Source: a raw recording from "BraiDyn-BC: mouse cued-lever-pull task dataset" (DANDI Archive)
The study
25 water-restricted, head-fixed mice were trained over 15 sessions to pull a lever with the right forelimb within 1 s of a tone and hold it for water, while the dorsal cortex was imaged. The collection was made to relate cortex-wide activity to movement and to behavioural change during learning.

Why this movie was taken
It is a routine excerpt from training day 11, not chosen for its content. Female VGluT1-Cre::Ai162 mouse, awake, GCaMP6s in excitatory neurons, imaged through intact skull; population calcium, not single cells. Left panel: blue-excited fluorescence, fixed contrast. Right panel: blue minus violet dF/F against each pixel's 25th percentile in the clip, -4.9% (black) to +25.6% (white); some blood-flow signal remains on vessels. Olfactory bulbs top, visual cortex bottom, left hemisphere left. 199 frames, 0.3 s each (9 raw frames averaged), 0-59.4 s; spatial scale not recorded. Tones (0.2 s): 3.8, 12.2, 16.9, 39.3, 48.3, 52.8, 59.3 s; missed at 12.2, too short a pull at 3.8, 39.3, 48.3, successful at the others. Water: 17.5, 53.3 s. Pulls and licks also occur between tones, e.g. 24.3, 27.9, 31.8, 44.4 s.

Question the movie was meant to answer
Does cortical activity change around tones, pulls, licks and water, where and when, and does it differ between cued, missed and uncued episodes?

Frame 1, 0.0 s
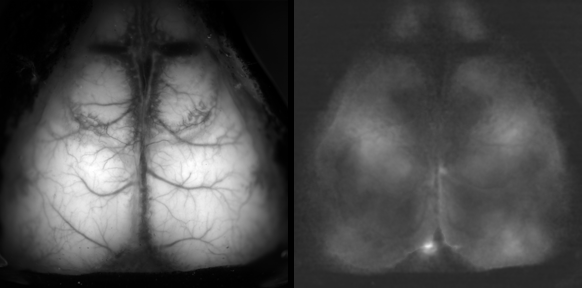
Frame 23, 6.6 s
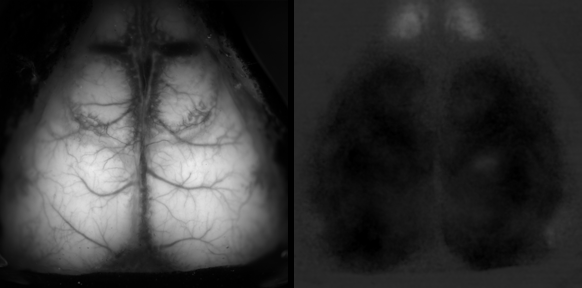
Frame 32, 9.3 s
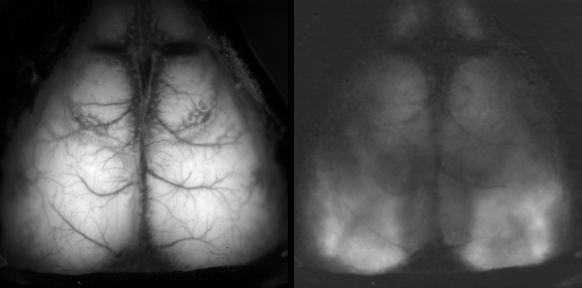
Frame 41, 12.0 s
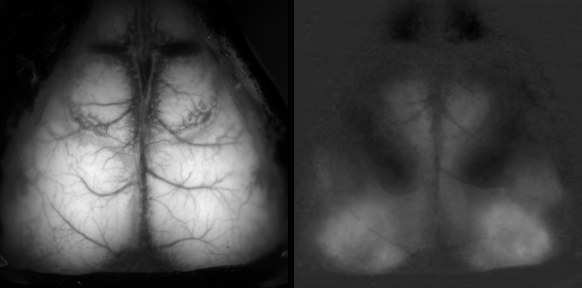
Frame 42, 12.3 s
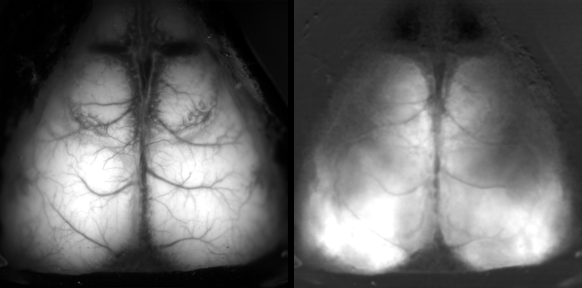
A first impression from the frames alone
Pull episodes recur about every 4 s whether or not a tone sounds, as if the mouse and its somatomotor cortex run on a self-paced cycle. From the logged times, pull episodes begin at about 0.1, 4.1, 7.8, 17.2, 21.5, 24.3, 27.9, 31.8, 35.2, 39.5, 44.4, 48.5 and 53 s. The intervals within each run are about 2.8-4.9 s, and cued and uncued episodes interleave. Widespread quiet separates several of them (6.6, 20.7, 30.3, 44.1 s). In the one long gap, 8.4-17.2 s, the pulling stops and large visual or cortex-wide activations come instead (9.3, 12.3, 14.7, 16.2 s). Inference: an internal slow arousal or motor-vigour cycle may set when the mouse can act, and a tone may succeed or fail partly by the phase at which it lands. The notes treat each episode singly and never raise this spacing. The background lists pulls with 'e.g.', so the series may be incomplete, and this is one minute from one mouse.

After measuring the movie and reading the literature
Four-second pull spacing follows the task's timer
The mouse's lever pulls do come about every four seconds, but the task itself sounds its tone about three to four seconds after the last pull or trial ends, so this spacing needs no hidden internal rhythm, although one-minute clips are too short to rule out a loose one.

Not tested first: whole-session pull times were unavailable, so neither a loose internal rhythm nor the cause of the late uncued pulls can be settled from one-minute clips.

A mouse that must wait for a tone can look rhythmic because the experiment keeps time for it. The reader's numbers hold. Fourteen pull episodes recur at a median of 4.1 s, cued and uncued interleaved. Forelimb-area cortex rises with them: the pull record explains 47% of limb signal, against 16% for the shifted-data limit. Several episodes are separated by quiet troughs, and visual-area events fill the 8.4-17.2 s gap.

The inferred cycle is not needed. The source paper sets the next tone 3-4 s after each trial, and a pull in that wait adds another 3-4 s. In this clip all seven tones come 3.4-4.1 s after the last release or, once, after a missed trial's window closed. Only 11% of the clip lies at such delays. In four other task movies four of seven tones fit and three are late, at 4.6-4.7 s; unlogged small pulls could explain those, but that is inference. So the five cued episodes are timed from earlier behaviour by the apparatus, and the long gap is two such waits joined by a missed tone. A simulated clockless player gives the same interval variability (0.44), with a somewhat shorter mean.

Onset phase is no more regular than shuffled intervals in any of six movies. Power was poor: tight clocks shared by six movies would be seen, clocks loose enough to match these intervals mostly would not. Against my reading, limb signal has a 0.2-0.35 Hz peak in five of six movies. It survives pull regression in two, one of them the rest clip, though not in this one. Pulls at rest, with no tones, also have a median interval of 3.6 s.

Uncued pulls cluster late: seven of nine follow release by 2.2-3.4 s, and a memoryless process is rejected for the gaps (p=0.017). Tone anticipation or a 1.5-2 s refractory period would both do; rest is not clearly different. The nearest paper opened, PMC9671502, reports self-paced pulls peaking at an imposed 3 s lockout in four of six mice.

Whether tone phase decides success cannot be tested, because missed, short and successful trials share nearly one delay. A preprint abstract claims a related effect with randomly timed cues. Inference: such tests in this dataset should control for time since the last pull.

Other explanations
1. Internal oscillator or arousal cycle near 0.25 Hz (about 8%). For: similar spacing at rest without tones; limb band peak in 5 of 6 movies, surviving pull regression in 2 of 6. Against: 0 of 6 movies keep phase beyond shuffled intervals; lag-1 interval correlations -0.27 to 0.18. A tight clock (jitter up to 0.6 s) shared by all movies is disfavoured; a loose one is not excluded.
2. Post-pull refractory or consummatory period (about 40% as cause of late uncued pulls). For: a 2 s dead time reproduces them. Against: pooled hazard in four other movies keeps rising past 2 s, though pooling and merged bouts may exaggerate that.
3. Memoryless pulling with schedule truncation only (about 8%). For: zero dead time is not rejected on interval CV (0.59 expected, P=0.10). Against: exponential rejected for release-to-pull gaps, main p=0.017.
4. Tone phase decides outcome: not testable. Main tones come at 3.4-4.1 s whether missed (3.8), too short (3.6, 4.1, 3.5) or successful (3.7, 3.4; 3.7 after a trial window), a check.
5. Processing or excerpting: the 0.3 s frame averaging, 25th-percentile baseline and violet subtraction cannot make the logged pull times, and 4 s is well sampled. Task clips nearly all have a first tone at 3.8-3.9 s, so excerpts look tone-aligned and that first tone is not independent; a one-minute excerpt can also look regular by chance. Merged or omitted small pulls would lower early hazards and could explain the 3 late tones. Right-panel saturation is negligible (0.02% white).

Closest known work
Nearest opened: PMC9671502 (passages): head-fixed mice, self-initiated lever pulls, widefield calcium; 4 of 6 mice have inter-pull intervals peaking at the imposed 3 s lockout. Same: pull spacing near a task's minimum time. Differs: no tone. PMC12307678 (opened): same dataset and the rule; no interval analysis. PMC12005370 (passages): rats in a delayed lever-release task make anticipatory responses during the wait; differs: species, release, lesions. PMC13738511 / PMC13746218 (abstract only): phase of a resting-derived rotational cortical mode at a 'randomly timed cue' predicts pulling. Same: the reader's phase idea. Differs: a neural mode, not a pull-interval cycle; the abstract does not name its mouse dataset. Left as new: nothing biological; only the caution that tones here are locked to the last pull.

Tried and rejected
Limb periodogram against AR(1): significant in 5 of 6 movies uncorrected, partly pull-locked, reported as counter-evidence. Body-movement autocorrelation: 2 s bins too coarse. Limb regions were placed by eye on main and reused for all mice. First Weibull fits stuck for other3 and bootstraps; redone by profile likelihood. Excess-CV check compressed by tone censoring; not used. Tone phase against outcome: delay hardly varies. The first report said all six testable tones in other movies fit; there are seven, and 3 are late (corrected). It also gave no power for the rhythm tests (added).

